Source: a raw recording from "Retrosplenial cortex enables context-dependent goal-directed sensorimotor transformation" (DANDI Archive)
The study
Thirsty head-fixed mice learn to lick for water within 1 s of a 3 ms single-whisker deflection, but only during one of two background noises, which alternate every 20 trials; licking after a tone is always rewarded. The authors ask how context changes the flow of cortical activity from sensation to movement.

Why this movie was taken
It is one of many task recordings, not chosen for its content. Awake male mouse RD056; widefield fluorescence of the left dorsal cortex through the skull, single cells unresolved. GCaMP6f in layer 2/3 excitatory neurons (line inferred): brighter means more population calcium, but blood volume also alters brightness. One dF/F panel, -1.0% (black) to +4.5% (white), relative to each pixel's 25th percentile in the clip; no haemodynamic, motion or bleaching correction applied here. Anterior right, lateral up, midline along the bottom; top right corner is outside the brain and can flicker. 200 frames, 0-29.85 s, each averaging 15 raw frames (0.15 s); 27.8 µm pixels, enlarged 2x. Brown noise (whisker rewarded). Whisker deflections at 2.9 s (first lick ~3.4 s, water) and 21.5 s (~22.1 s, water); no-stimulus trial at 14.0 s, no lick. Other movements unlisted. Approximate atlas positions (x from left, y from top, %): whisker S1 (36,42), whisker S2 (34,26), tongue/jaw S1 (61,41), tongue/jaw M1 (74,52), anterolateral motor (80,66), whisker M1/M2 (70,81), retrosplenial (43,90).

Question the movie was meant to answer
Does cortical fluorescence change around whisker deflections, licking and the no-stimulus trial, and if so where and when?

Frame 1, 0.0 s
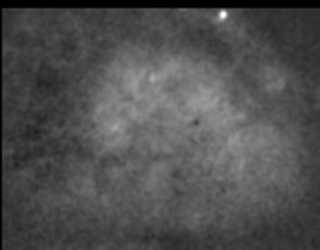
Excitatory neurons in layer 2/3 across the left dorsal cortex are being read out together. When they fire, calcium enters and GCaMP6f brightens, so each pixel pools many cells and their processes, with blood volume mixed in. Known wiring suggests the route under test: a whisker deflection reaches whisker S1 and S2 through brainstem and thalamus, these areas excite whisker motor cortex, and, if the mouse chooses to lick, activity engages tongue/jaw and anterolateral motor cortex. Licking then returns touch and movement signals to tongue/jaw S1. In this brown-noise context the deflection predicts water, so sensation should be allowed to drive licking; the no-stimulus trial tests what cortex does without that cue.

Now, 2.9 s before the first deflection, the cortex is awake and modestly active rather than silent. Signal is raised by about 1.5–2% along an arc from whisker S1 to tongue/jaw S1, and by about 1–1.5% in frontal motor cortex, while posterior and retrosplenial regions sit nearer baseline. This pattern probably reflects spontaneous whisking, small face movements or arousal, or a fading earlier event, but unlisted movements and uncorrected blood signals prevent a choice. Any evoked response must be judged against this uneven, shifting background.

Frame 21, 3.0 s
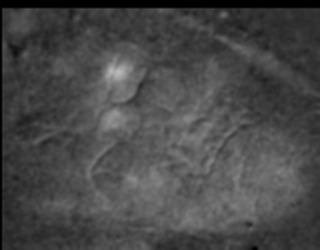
The whisker deflection has now reached cortex: about 0.1 s after it, two compact patches have brightened over whisker S2 and whisker S1, S2 more strongly (peaks near 2.9% and 2.1%). Both regions were at baseline just before the cue, so this fits a fast sensory volley through thalamus, with S1 and S2 exciting each other; in other mice a single-whisker deflection evokes the same two focal responses (PMC8285666). At 0.15 s per frame, their order cannot be read. It precedes the first lick by about 0.4 s, and frontal motor cortex shows only a diffuse glow, partly present beforehand, so a motor response is not yet established. Paired light and dark vessel edges reveal that the brain has shifted, but edge artefacts would not readily produce these two compact patches.

Earlier, an unprompted event began at 1.1 s medial to whisker S1, probably in hindlimb or trunk S1, peaked near 4% at 1.7–1.8 s with weaker, widespread activation that included whisker S1, and faded by 2.5 s. Vessel edges at 1.5 s suggest a body movement, so strong signals here need no whisker cue.

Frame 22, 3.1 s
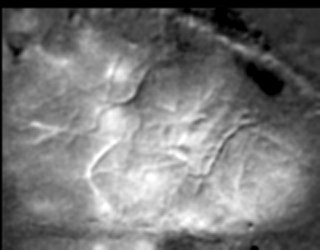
Within one 0.15 s frame, activity has gone from a local whisker response to engaging much of somatosensory cortex, still about 0.2–0.3 s before the first lick. Whisker S1 and S2 both strengthen to about 4%, S1 catching up and broadening; S2 stands out less only because its surroundings brighten too. Strong signal now fills medial and central somatosensory cortex (probably limb and trunk S1). Lateral orofacial cortex lags, so this is not a selective tongue/jaw response.

The spread probably combines excitation relayed from S1 and S2 with a whisk or body movement triggered by the touch, plus lick preparation; these cannot be separated here. The strip near the midline and the whisker motor area also step up by 2% or more, but they do so in the frame where vessel edges jump to near full strength. A GFP control mouse of this study, whose signal ignores calcium, shows midline and whisker-motor rises of 2–3% when its brain shifts during the task, so displacement could account for much of the signal there and a frontal motor response is not secure. A blood-volume response to the whisker stimulus would normally be slower, so calcium likely contributes most to the somatosensory rise.

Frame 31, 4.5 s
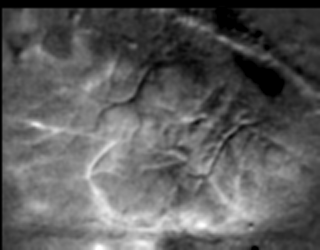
Cortical activity has passed from the whisker areas to the orofacial areas as the mouse licks, then largely subsided. At 3.3 s, just before the first lick (~3.4 s), S2 was fading and tongue/jaw S1 was rising, but its lateral part stayed dim. By 3.6 s tongue/jaw S1 dominated, saturating the display (above 4.5%), with tongue/jaw M1 and the anterolateral motor area peaking alongside it, while whisker S1, S2 and medial somatosensory cortex had fallen back. This order fits tongue, jaw and water contact driving sensory cortex once licking begins; the earlier rise could include preparation or mouth movement before spout contact. Motor and sensory areas peak in the same frame, so a motor command cannot be isolated.

Tongue/jaw S1 then declined from 3.8–3.9 s and is back near its pre-cue level, about 1%, at 4.5 s, while signal of about 3% persists along the midline and whisker M1/M2. Reduced firing and calcium clearance probably explain much of the orofacial decline, but a delayed blood-volume increase could deepen it, so it does not show that licking stopped. Persistent vessel edges suggest that the lasting midline and whisker-motor signal is largely brain displacement.

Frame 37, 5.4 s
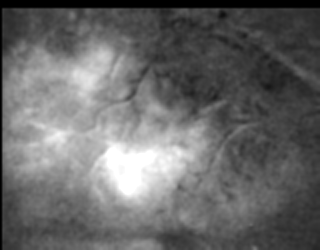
Cortex now produces a second strong body-area event with no listed stimulus, probably because the mouse shifts its posture or limbs. Little changes until 5.0 s; faint rises appear at 5.1 s, and by 5.3 s two foci saturate medial to whisker S1, probably in hindlimb and trunk S1, with a separate patch near S2. By 5.4 s the medial foci have merged and spread anteriorly, perhaps into forelimb S1, and posterior cortex has brightened, while the S2-side patch has started to fade. That pairing suggests body touch or proprioception reaching S1 and S2 together. Whisker S1 is only moderately raised, and orofacial and frontal motor cortex stay comparatively dim, so this is not a repeat of the lick pattern.

Vessel edges collapse as the event begins, so the brain moved back toward its usual position, which supports a movement. The midline signal I described as persisting fades with those edges, so it was probably largely displacement rather than sustained activity.

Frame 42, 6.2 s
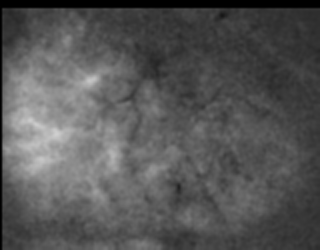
The body-area event has a second surge and then ends quickly, probably a continued or repeated limb or trunk movement feeding touch and proprioception into S1. Medial somatosensory cortex stays strongly active through 5.6 s. At 5.7 s it peaks as two adjoining saturated foci, the larger one anterior to the earlier brightest spot, probably because the emphasis moves among trunk and hindlimb representations. The S2-side patch rises again with them, so the fading I noted at 5.4 s was only a brief dip. Whisker S1 joins at about 3%, so the movement may have included the whiskers, though a brief return of brain displacement could inflate this frame. Tongue/jaw and frontal motor cortex never join strongly, which argues against licking.

From 5.8 s both foci shrink, and by 6.2 s only weak remnants are left. That fall is compatible with firing stopping and GCaMP6f calcium clearing, though a blood-volume rise could deepen it. Posterior, probably visual and parietal, cortex stays near 3% and is now the most active region, perhaps reflecting arousal or visual input; vessel-like streaks there leave a motion or blood contribution possible.

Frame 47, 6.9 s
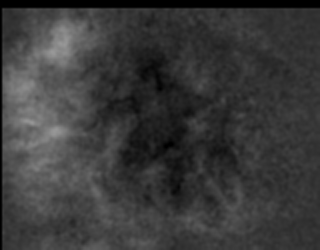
Dorsal cortex is falling quiet after the body-area event, and its middle regions now drop below the reference baseline. The undershoot develops progressively, starting in limb and medial somatosensory cortex by 6.5 s. By 6.9 s it spans much of the territory between whisker S1 and whisker motor cortex, with a separate dark spot lateral to it, while whisker S1 also dims.

Reduced firing probably contributes, but the timing, about 1 s after the 5.7 s peak, also suits blood vessels dilating in response to that activity and absorbing more light. Dark vessel branches within the region support this. The dip extends beyond the earlier foci, so it is not simply their local after-effect, and it cannot be read as active inhibition.

Posterior cortex fades more slowly. Its persistent vessel-like streaks keep some of that signal suspect. A compact posterolateral patch, perhaps auditory cortex, stands out by 6.9 s; no listed event explains it, and it may be spontaneous.

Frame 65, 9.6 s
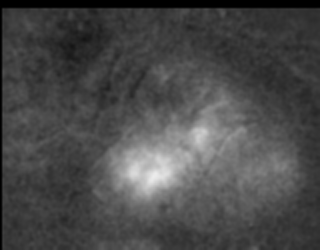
Cortex now produces a third strong unprompted body-area event, probably another limb or trunk movement. Medial somatosensory cortex is only weakly active at 9.2 s, yet by 9.6 s a large focus medial and anterior to whisker S1, probably hindlimb or trunk S1, is near the top of the range. A smaller focus lies just medial to tongue/jaw S1, perhaps in forelimb S1, and frontal motor cortex rises moderately. Whisker S1 and S2 stay low, unlike the cue response, and the S2-side partner of the 5.3 s event is missing. Vessel edges reappear, supporting movement.

Before this, the central undershoot ended by 7.5 s as a weak, broad rise of about 1% spread over most of dorsal cortex, so renewed firing probably helped the passing blood-volume dip to disappear. Weak activity then shifted between posterior cortex, a small medial S1 focus (8.6–9.0 s) and a focus near tongue/jaw S1 (9.0–9.3 s), probably spontaneous or arousal-related. The posterolateral patch lasted to about 7.6 s, and cortex at and just anterior to it was below baseline at 8.2 s, perhaps a similar delayed blood effect. Posterior cortex falls as the body areas rise, but inhibition cannot be inferred.

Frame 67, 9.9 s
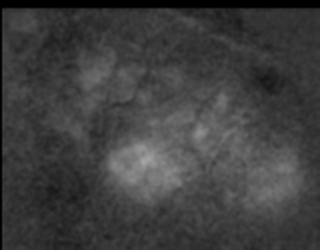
The body-area event is already waning, probably because the limb or trunk movement, and the touch and proprioception it fed into S1, has eased. The medial S1 focus loses much of its signal by 9.8 s and then falls little further, remaining a broad, moderately active area at 9.9 s; the probable forelimb spot shrinks too. Such a quick drop fits reduced firing with fast GCaMP6f calcium clearance, but vessel edges fade at 9.8 s and return at 9.9 s, so brain movement may contribute.

Frontal motor cortex outlasts this decline, holding a weak but distinct patch around and medial to the anterolateral motor area. No lick is listed, so it may reflect continuing movement or arousal rather than a lick command.

At 9.9 s a faint rise appears at and just behind S2, with weaker signal toward whisker S1. It could be a late counterpart of the S2-side patch I called missing at 9.6 s, but one frame with sharp vessel edges cannot settle that.

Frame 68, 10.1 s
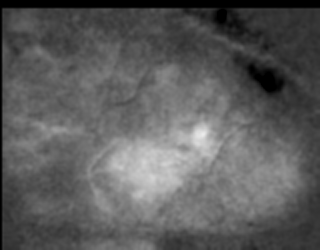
The body-area event surges again, probably because the mouse makes a renewed or larger limb or trunk movement, so the waning I described at 9.9 s was only a brief lull. Within one frame, medial S1 regains strong activity across a broader field extending anteriorly. The probable forelimb S1 spot rises most sharply and is now the brightest focus, so forelimb touch or proprioception may now contribute more. Frontal motor cortex, including whisker M1/M2, brightens broadly, while tongue/jaw S1 rises only moderately, unlike its saturation during licking.

Posterior cortex and whisker S1 also rise weakly, as a movement- or arousal-linked activation could produce. The faint S2 patch no longer stands out, so a late S2 partner is not supported.

Sharper vessel edges and dark spots along the anterolateral brain margin point to brain displacement, which makes the streaks and midline strip unreliable. The area outside the brain barely changes, arguing against a lamp flicker, but motion could inflate the diffuse rise.

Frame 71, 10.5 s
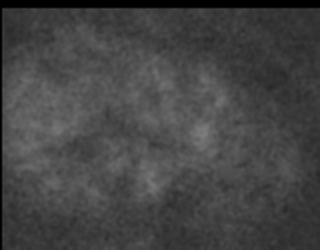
The body-area event ends within about 0.4 s, probably because the limb or trunk movement stops and its touch and proprioceptive drive to S1 falls away. Medial S1 weakens first, dimming at 10.2 s and losing most of its signal by 10.4 s. The probable forelimb S1 spot stays strong at 10.2 s and is still the brightest focus at 10.4 s, so forelimb input may outlast hindlimb or trunk input. Only faint remnants of both are left at 10.5 s, a speed compatible with GCaMP6f calcium clearance. Blood volume could contribute, but no broad undershoot like that at 6.9 s has appeared yet.

Vessel edges vanish by 10.2 s while both foci survive, which supports real activity there. The broad frontal rise I described at 10.1 s shrinks with those edges to an anterior patch, so much of it, including around whisker M1/M2, was probably motion. Posterior cortex stays weakly raised, perhaps reflecting arousal.

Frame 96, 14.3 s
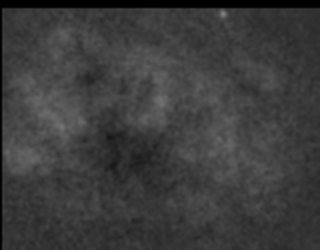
The no-stimulus trial begins at 14.0 s, and by 14.3 s cortex shows neither the paired whisker S1/S2 response nor the broad activation that followed the deflection. Tongue/jaw S1 and frontal motor cortex are only weakly raised, by about 0.6%, consistent with no touch and no lick. The dip now in medial S1 could hide a small response there.

Spontaneous body-area activity frames this trial. The undershoot not yet visible at 10.5 s develops from 10.8–11.0 s and spreads over whisker S1 and central cortex by 11.1 s, about 1 s after the 10.1 s surge, again suiting delayed vessel dilation plus reduced firing. Two body-area events follow. The first starts broadly at 11.7 s, with vessel edges, and peaks at 11.9–12.0 s in probable hindlimb/trunk S1 before shrinking to a small focus by 12.3 s; another central undershoot follows at 12.8–12.9 s. The second peaks at 13.2–13.4 s as a band from medial S1 to probable forelimb S1 and is waning by 13.7 s. It precedes the trial, so the trial did not cause it; its territory has since dimmed.

The posterolateral patch is active at 12.5–13.1 s, brightest near 12.6 s, perhaps spontaneous or sound-related auditory activity.

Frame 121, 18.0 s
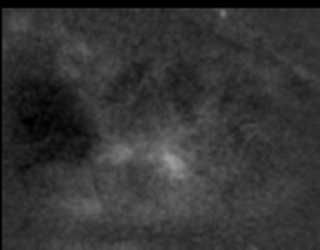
The no-stimulus trial contains no whisker- or lick-like sequence, but a body-area event follows about 0.4–0.6 s after its start. A diffuse rise with vessel edges appears at 14.4 s. By 14.6 s medial and central S1, with probable forelimb S1, reach about 2–3%, and whisker S1, S2 and frontal motor cortex about 1–1.5%; the whole pattern is fading by 14.9 s. Neither the compact S1/S2 patches nor the lick-related tongue/jaw saturation appears, so an unlisted limb or trunk movement is the likely cause. By 15.3–15.5 s central cortex falls below baseline, again suiting reduced firing plus delayed vessel dilation.

Medial S1, probably hindlimb/trunk, then fires strongly at 16.5 s (about 4%) with a patch just behind S2, repeating the pairing at 5.3 s. Medial S1 has halved by 16.8 s and largely fades by 17.4 s, while the S2-side patch outlasts it. Two smaller medial foci appear at 18.0 s, the anterior one brighter, probably from another limb or trunk movement. Vessel edges leave some displacement possible.

Posterior, probably visual, cortex is active at 15.5 s, dark by 16.1 s and still a sharply bounded dip at 18.0 s. Vessel dilation could start this, but its roughly 2 s persistence suggests that sustained low firing may contribute; inhibition remains unproven.

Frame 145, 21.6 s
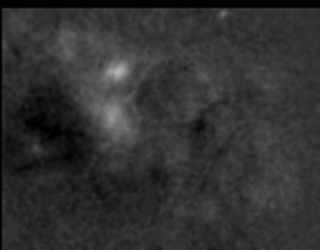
The second rewarded deflection has now reached cortex: about 0.1 s after it, compact patches stand out over whisker S2 and whisker S1, S2 again brighter (peaks near 2.8% and 2.2%). This repeats the 3.0 s pattern, strengthening the reading of a sensory volley through thalamus with S1-S2 exchange. Tongue/jaw S1 and frontal motor cortex stay near baseline, about 0.5 s before the first lick, so licking cannot explain the patches.

The cue follows spontaneous body-area activity. Medial S1 peaked strongly at 18.2 s, fell quiet by 18.6 s, was active again at 19.7–20.0 s and dipped below baseline at 20.4 s. A wider event then began at 20.9 s with whisker S1 leading, and at 21.0 s medial S1, whisker S1 and S2 were all at about 2–3%. Such an event, probably whisking or whisker contact within a limb or trunk movement, ended only about 0.3 s before the cue. It may leave the weak glow around S2 and S1, so the evoked amplitude is uncertain.

Posterior cortex partly recovered, then darkened again. Vessel-like dark branches there favour a blood-volume or displacement contribution over the sustained low firing I suggested.

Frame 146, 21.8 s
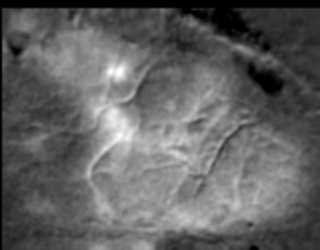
The whisker response now recruits much of somatosensory cortex within one 0.15 s frame, still about 0.3 s before the first lick. Whisker S2 and S1 strengthen to about 4%, near the top of the range, and S1 broadens, so the sensory response is still growing. This repeats the local-to-widespread order of the first deflection and fits S1/S2 passing excitation onward, mixed with a touch-triggered whisk or body movement and possible lick preparation. Unlike at 3.1 s, S2 remains prominent and medial S1 rises only moderately, so strong limb/trunk activation is not a fixed part of the cue response. Tongue/jaw S1 rises to about 2.3%, about half its earlier lick-related peak.

Sharp vessel edges and dark spots along the anterolateral margin show marked brain displacement in this very frame. Whisker M1/M2, the anterolateral motor area and the midline brighten with them, and a GFP control mouse of this study shows comparable rises in whisker M1/M2 and along the midline when its brain shifts. The diffuse frontal rise, and part of the tongue/jaw rise, may therefore be displacement, and a relay to frontal motor cortex is not established. The posterior dip largely disappears in this single frame, too fast for blood-volume recovery alone; displacement probably contributes.

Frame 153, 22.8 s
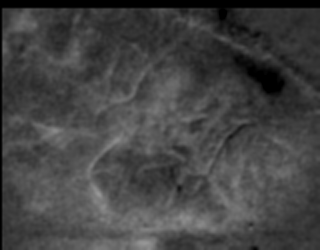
The second cue response moves from whisker areas to orofacial cortex as licking begins, then subsides, repeating the first trial's order. By 21.9 s, S2 has faded and S1 is weakening, while central somatosensory cortex and a medial focus, probably hindlimb/trunk S1, brighten; limb/trunk recruitment was therefore late rather than largely absent, which weakens my 21.8 s contrast with the first trial.

Tongue/jaw S1 is already near 3% at 21.9 s, before the first lick (22.1 s), although brain displacement inflates this value. Around the lick its lateral part joins, and it peaks at about 3.4% at 22.2 s, less than in the first trial, with frontal motor cortex moderately raised. Tongue, jaw and water contact probably drive the peak, while the earlier rise could include preparation or mouth movement. It is already falling by 22.5 s and is only faintly raised at 22.8 s, which fits less firing and calcium clearance but does not show that licking stopped.

Medial S1 darkens from 22.5 s, probably from reduced firing plus delayed vessel dilation after the 21.0 and 21.9 s activity. Persistent vessel edges mean displacement could affect the frontal and midline signal.

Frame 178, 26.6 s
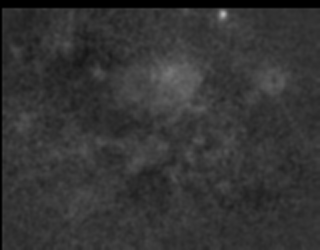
Cortex returns to body-area activity after the second reward, then quiets. Medial S1, probably hindlimb/trunk with its anterior neighbours, starts to rise at 23.0 s and by 23.3–23.4 s nears the top of the range in several foci while a patch beside S2 brightens, repeating the earlier pairing and suggesting another limb or trunk movement. Activity then contracts to one saturated medial focus at 23.9 s and collapses by 24.3 s. A second, smaller surge follows at 24.5–24.8 s (about 3%), probably renewed movement, and fades by 25.2 s, as posterior cortex stays moderately raised.

Tongue/jaw S1 and adjoining motor cortex are below baseline at 23.4–24.3 s, over 1 s after their lick response. Delayed vessel dilation suits this: GFP control mice of this study show similar or deeper orofacial dips after licking. It may therefore mask residual firing, so unrecorded licking cannot be ruled out. Medial S1 darkens in turn by 25.4 s and largely recovers by 26.6 s. Vessel edges have vanished by 25.4 s, so the brain probably settled back too.

Without a listed cue, a moderate orofacial rise of about 1.5% builds from 25.5 s and lasts to 26.3 s. By 26.6 s only a weak patch persists lateral and posterior to the tongue/jaw S1 position, perhaps reflecting small face movements or spontaneous activity.

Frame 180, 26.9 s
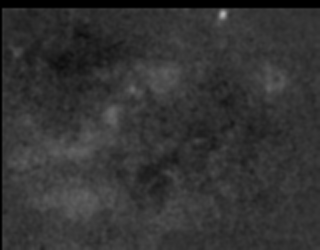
Weak spontaneous activity now shifts from orofacial cortex toward whisker S1 and posterior cortex, without a listed cue. The patch lateral and posterior to the tongue/jaw S1 position narrows by 26.7 s and is faint by 26.9 s, compatible with a brief bout of firing ending and calcium clearing. Meanwhile a posterior band brightens at 26.7 s. By 26.9 s it reaches toward a small focus at whisker S1, and a separate patch appears in posteromedial cortex, probably medial visual or neighbouring retrosplenial cortex.

Self-generated whisking, arousal or visual input could engage these areas, but no recorded behaviour identifies the cause. S2 shows no matching patch and frontal motor cortex stays quiet, so this does not resemble the deflection response. These changes are small and the whisker focus rests on one frame, so a travelling wave cannot be claimed.

Cortex behind and lateral to S2 darkens further, and medial S1 keeps a local dip; reduced firing and blood volume remain inseparable.

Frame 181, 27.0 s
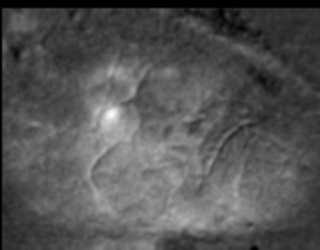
Whisker S1 now fires strongly without a listed deflection, probably because the mouse whisks or its whiskers touch something during a body movement. A compact focus reaches near the top of the range, with a weaker, patchy rise around S2. The S1 focus sits where the faint one appeared at 26.9 s, before vessel edges sharpened, so that activity was a real start. My statement that the event did not resemble the deflection response now holds only partly: the S1/S2 pairing is present, but S1 leads in strength, whereas S2 was brighter early after both cues. The compact focus suggests input from one or a few whiskers.

Medial somatosensory and frontal motor cortex also rise moderately within this one frame, while tongue/jaw S1 stays far below its lick-related level. Strong vessel edges and dark spots along the anterolateral margin show brain displacement, which supports movement but may inflate this broad rise. The medial S1 dip fills in too fast for blood-volume recovery alone.

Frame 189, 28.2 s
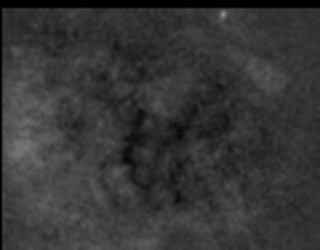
The unprompted whisker event becomes another body-area event, probably because whisking or whisker contact was part of a larger movement. By 27.2 s medial S1 fires strongly and broadly, with a small focus posterior to the tongue/jaw S1 position, while whisker S1 stays bright; by 27.4 s the whisker focus is gone. Medial S1 and a weaker frontal motor rise survive as vessel edges fade at 27.6 s, so the broad rise I questioned at 27.0 s was at least partly real activity.

At 27.8 s a second surge produces two intense foci, probably hindlimb/trunk S1 posteriorly and forelimb S1 anteriorly, suggesting renewed limb movement. Tongue/jaw S1 does not repeat its lick response.

Activity collapses to faint remnants by 28.1 s, and by 28.2 s central cortex falls below baseline in dark branches. Reduced firing and calcium clearance probably combine with vessel dilation, about 1 s after the first surge; posterior cortex stays weakly raised.

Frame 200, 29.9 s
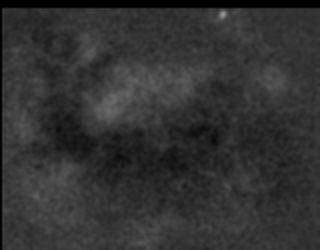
Medial and central somatosensory cortex sinks into the deepest undershoot so far after the two movement-linked surges, then whisker and face cortex weakly reactivate. By 28.5 s, about 0.7 s after the 27.8 s surge, probable limb/trunk S1 falls to the display floor (-1% or below), with a separate dip behind and lateral to S2. As calcium clears from the cells, it probably unmasks light absorption by dilated vessels; reduced firing may add to the dip.

The central dip then refills over more than 1 s, much slower than the preceding collapse. At 29.3 s a shallower dimming spreads over whisker S1 and posterior cortex, ending their weak activity. By 29.9 s a band of roughly 1% joins whisker S1 to orofacial S1, resembling the arc at 0 s; without a listed cue, small whisker or face movements are a likely cause.

Thus cue responses repeat in order, but spontaneous activity and blood-volume effects continually shift their baseline.

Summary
Layer 2/3 excitatory neurons report touch, movement and probably spontaneous activity as summed calcium, mixed with blood-volume changes and brain displacement. After both rewarded deflections, whisker S2 and S1 brighten within about 0.1 s (3.0, 21.6 s) and reach about 4% one frame later. Medial and central somatosensory cortex join within a frame or two (3.1, 21.8–21.9 s), before licking. Tongue/jaw S1 starts rising before the first lick, partly through displacement, peaks just after it (3.6, 22.2 s), probably driven by tongue, jaw and water contact, then subsides within about 1 s.

Outside these responses, medial S1, probably limb and trunk, repeatedly fires without a listed stimulus (1.7, 5.3–5.7, 9.6–10.1, 12.0, 13.4, 14.6, 16.5, 18.2, 19.7, 21.0, 23.3–23.9, 24.6, 27.2–27.8 s), sometimes with S2. Vessel edges that shift in many of these suggest body movements. Several events precede below-baseline dips (6.9, 11.1, 12.9, 15.5, 28.5 s), probably combining reduced firing with delayed vessel dilation. Cue responses therefore ride on a continually moving baseline.

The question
Partly answered. Fluorescence clearly changes after both deflections: locally in S2 and S1 (3.0, 21.6 s), then through much of somatosensory cortex (3.1, 21.8–21.9 s), then most strongly in tongue/jaw S1 just after the first lick (3.6, 22.2 s). Frontal motor areas also brighten before licking, but in the frame when the brain shifts. GFP control mice of this study show midline rises of about 3% and whisker M1/M2 rises of up to about 2% with such shifts, so an early frontal response is not established. In the first trial, tongue/jaw M1 and the anterolateral motor area peak with licking (3.6 s). The no-stimulus trial lacks the whisker-to-tongue sequence, but a movement-like event of about 2–3% occurs 0.4–0.6 s after its start (14.4–14.7 s), so one such trial is not a quiet baseline. Two rewarded trials cannot give reliable amplitudes. Displacement, blood volume and unlisted movements prevent separating a lick command from movement feedback. With brown noise alone, the movie cannot show an effect of context.

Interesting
1. S2 outshines S1 in the first frame after both cues here, whereas S1 leads unprompted events at 20.9 and 27.0 s, the latter at nearly the same S1 site as the cue. Imposed and self-generated touch may recruit S2 differently. Confidence is low: in another recording of this mouse, S1 is at least as bright as S2 after all three deflections. Compare many matched events using whisker video and faster, motion-corrected imaging.

2. Medial S1 and an S2-side patch activate together at 5.3, 16.5 and 23.4 s, but not clearly at 9.6 s. The partnership may depend on which body part moves. The pairing is moderately certain, its cause uncertain. Film limbs and trunk, map their touch responses, and test whether silencing limb/trunk S1 reduces the S2 signal.

3. Undershoots bottom out about 0.7–1.5 s after strong events and can extend beyond the active foci (6.9 s), as if vessel responses spread further than firing. A blood contribution is likely, because GFP control mice show orofacial dips of about 1–2% after licking; its share here is unknown. Record calcium-independent fluorescence or reflectance, with electrodes inside and outside the foci, to separate dilation from reduced firing.

